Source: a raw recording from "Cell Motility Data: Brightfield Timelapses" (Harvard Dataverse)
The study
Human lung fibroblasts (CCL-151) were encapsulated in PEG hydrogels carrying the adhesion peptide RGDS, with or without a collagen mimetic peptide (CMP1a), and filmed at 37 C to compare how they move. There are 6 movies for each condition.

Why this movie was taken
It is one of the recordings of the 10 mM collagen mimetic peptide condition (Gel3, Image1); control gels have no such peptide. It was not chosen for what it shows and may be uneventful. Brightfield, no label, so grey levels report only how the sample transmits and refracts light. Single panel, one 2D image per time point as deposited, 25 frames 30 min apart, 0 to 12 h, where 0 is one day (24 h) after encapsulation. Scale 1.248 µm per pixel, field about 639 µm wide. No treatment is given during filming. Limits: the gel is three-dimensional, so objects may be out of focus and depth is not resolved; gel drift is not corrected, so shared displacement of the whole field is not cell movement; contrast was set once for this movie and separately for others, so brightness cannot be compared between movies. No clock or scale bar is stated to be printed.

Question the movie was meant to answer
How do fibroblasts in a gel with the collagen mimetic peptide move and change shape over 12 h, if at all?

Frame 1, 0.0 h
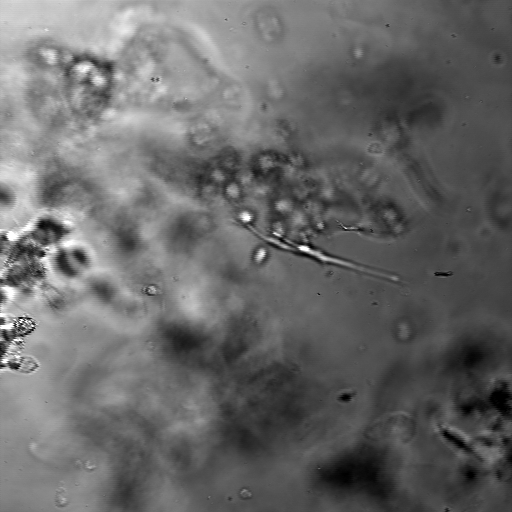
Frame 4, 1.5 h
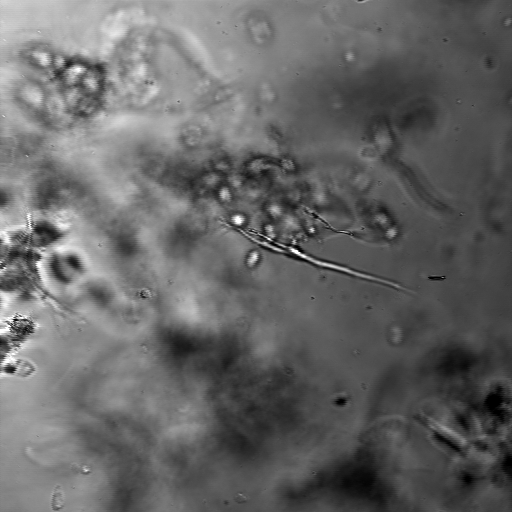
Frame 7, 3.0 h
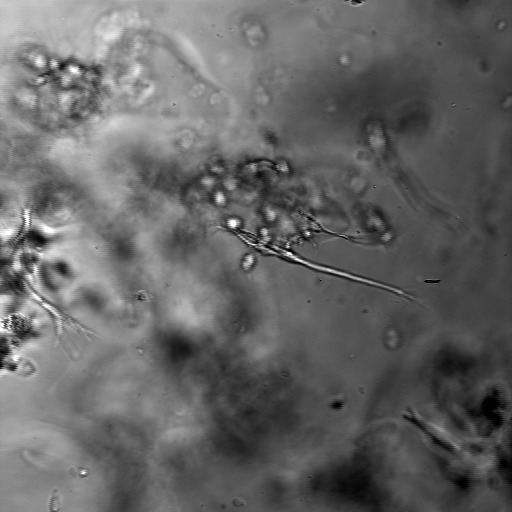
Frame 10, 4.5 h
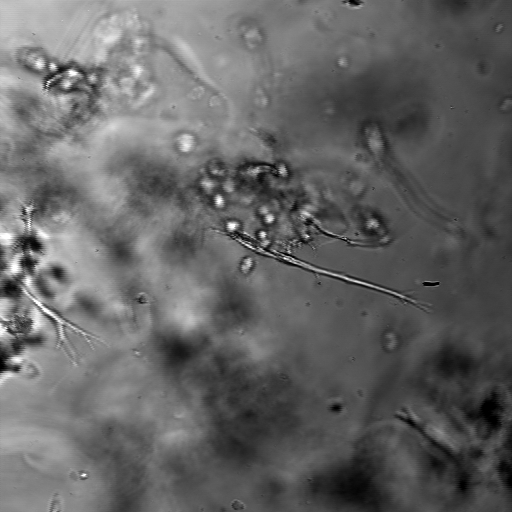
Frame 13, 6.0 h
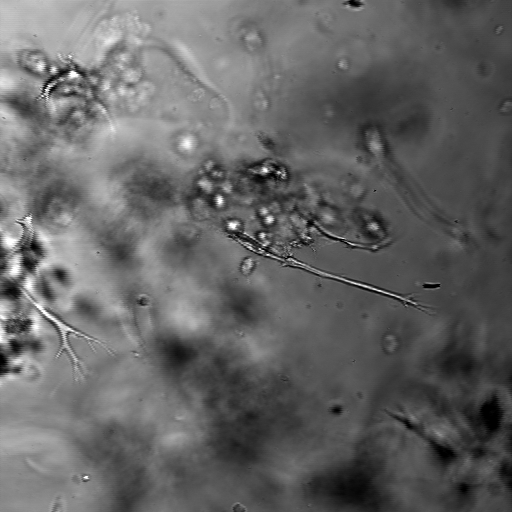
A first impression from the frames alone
A second living tip emerges at the end of a smooth outline that was there from the start. Seen: a smooth curved outline is faintly present at 0 h. From about 7 to 12 h its lower end looks continuous with the small body whose process grows a spiky tip, and fine speckles become visible along or inside the arc. The upper-left fibroblast also sends a process toward the cloud where the arc begins. With the curved process beside the granular mass, this makes two places in one field where a protrusion lies on a pre-existing smooth line. Inference: the arc could be a boundary between gel domains that guides cells as a soft seam, or the edge of one very long, thin, out-of-focus cell whose tip is only now in view. The speckles could be peptide particles, vesicles or cell deposits. The two readings make different predictions: a gel boundary should stay fixed in the gel, while a cell edge should move.

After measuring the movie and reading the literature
Fibroblast process reaches a line in gel
In one movie of a peptide-containing gel, one thin cell process grew until its tip lay beside the end of a smooth curved line that was already there, but the process had not followed the line by the end of filming and the meeting may be chance or overlap at different depths.

Several tests the idea needs cannot be run: no depth stack says whether arc and tip share a plane, no stain says whether the arc is gel or membrane, and no cell-free gel was filmed. The test that could be run, whether the process follows the arc, came out against it.

The arc is real and its ridge is measurable in all 25 frames of this one movie. Sharp debris stays within a pixel after registration, two stage jumps included. Against that frame the arc's lower limb is still from 5 to 12 h, x=241-243, also while the tip arrives. Before 5 h it shifts 4-6 px, and its upper flank narrows by up to 12 px across the movie, as its edge sharpens. A blurred neighbour shifts alike, so I infer changing focus, though early movement is not excluded. The speckles become countable with the same sharpening, so deposition is not shown.

One process grows. It shows at 4.5-5 h, is lost from view, returns, swings from horizontal to up-left, and from 9 to 12 h its tip advances about 19 um by hand reading, while its base stays sharp. Focus drift could inflate this rate but hardly the change of direction.

The process does not lie on the arc: 0 of 25 points along it fall within 3 px, it runs 48 degrees off, and its tip stops 5 um short in projection. A random direction from the same base would end as near in 8.9% of cases. For one event picked after the fact, that is unremarkable. A faint band from body to arc end is crossed by the process and may be a halo made by filtering.

A similar smooth outline stands in the one other peptide movie opened. A motile cell passes its end and leaves without tracking it, and by eye the outline stays put. I recognised none in two controls, by eye only, with some overexposed display. Two against two cannot tie outlines to the peptide.

My reading, about 0.65, is a static outline of unknown nature, with an ordinary fibroblast process that comes up to its end in projection. Guidance by a seam stays at about 0.08.

The nearest paper I opened shows cells following designed interfaces between gel domains (PMC10980809), so even the guided reading would be a further case of known behaviour. What is left unexplained is the outlines themselves. The source article was unavailable and the record is silent.

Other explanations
1. Gel boundary that guides the tip as a soft seam, about 0.08. For: the tip heads to the arc end; a faint band predates the later outgrowth; outlines seen in 2 of 2 peptide and 0 of 2 control movies. Against: 0 of 25 process points on the arc, 48 degrees off, the band is crossed, 8.9% chance for a random direction, 0 of 1 following in the second movie.
2. Arc is the edge of a long, thin, mostly still cell or sheet, about 0.17; arc and tip one cell, under 0.05 of that. For: it encloses granules and speckles, and the early 4-6 px shift could be real movement. Against: fixed from 5 to 12 h; tip comes from a separate body and a 5 um gap remains.
3. Focus drift alone makes the tip seem to emerge, about 0.10. For: arc, body and speckles all sharpen throughout, and the process vanishes at frames 12-13. Against: it changes direction between frames 17 and 19, and its base stays sharp while the tip advances in frames 19-25. A tilted process coming into focus could still inflate the growth rate.
4. Different depths, meeting only in projection: not excluded and compatible with the best reading.
5. Speckles as new deposits or vesicles: not settled; the count follows focus.

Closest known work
Nearest: PMC10980809 (opened in passages), bicontinuous gelatin/hyaluronic acid gels where cells use domain interfaces as outward paths. Same: cells meeting an internal interface in a 3D gel. Different: interfaces there are designed and identified, and following is observed; here the outline is unidentified and following is not seen. What is left as new: only the unexplained outlines in 2 of 2 peptide movies, not a behaviour.
PMC10034521 (opened in passages): stiffer microdomains in alginate guide stromal cells. Same: response to gel heterogeneity. Different: polymer, cells, intended domains.
PMC13306593 (opened in passages): collagen mimetic peptides in PEG gels, with aggregates noted in purification. Same material family. Different: T47D cells; no seam or outline in the passages read.
PMC3857815 (abstract only): dermal fibroblast and HT-1080 migration in degradable PEG gels; no internal boundary.

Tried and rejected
Single-template debris tracking slipped at the stage jumps and was replaced by phase correlation checked on six landmarks; of these the blurred 'gtop' and 'lens' shift by 5 px, the sharp ones by 1 px. Automatic tip detection failed at frames 23-25. My first draft called the arc fixed over 12 h; the per-frame ridge limits this to 5-12 h. A direction-chance test was added: 8.9%, one event, chosen afterwards, arc hand-digitised. The arc in the second movie was checked by eye after registration, not measured. Filtering (bandpass, plane subtraction) can create or strengthen halos, including the faint band; the arc and process are visible in unfiltered frames.

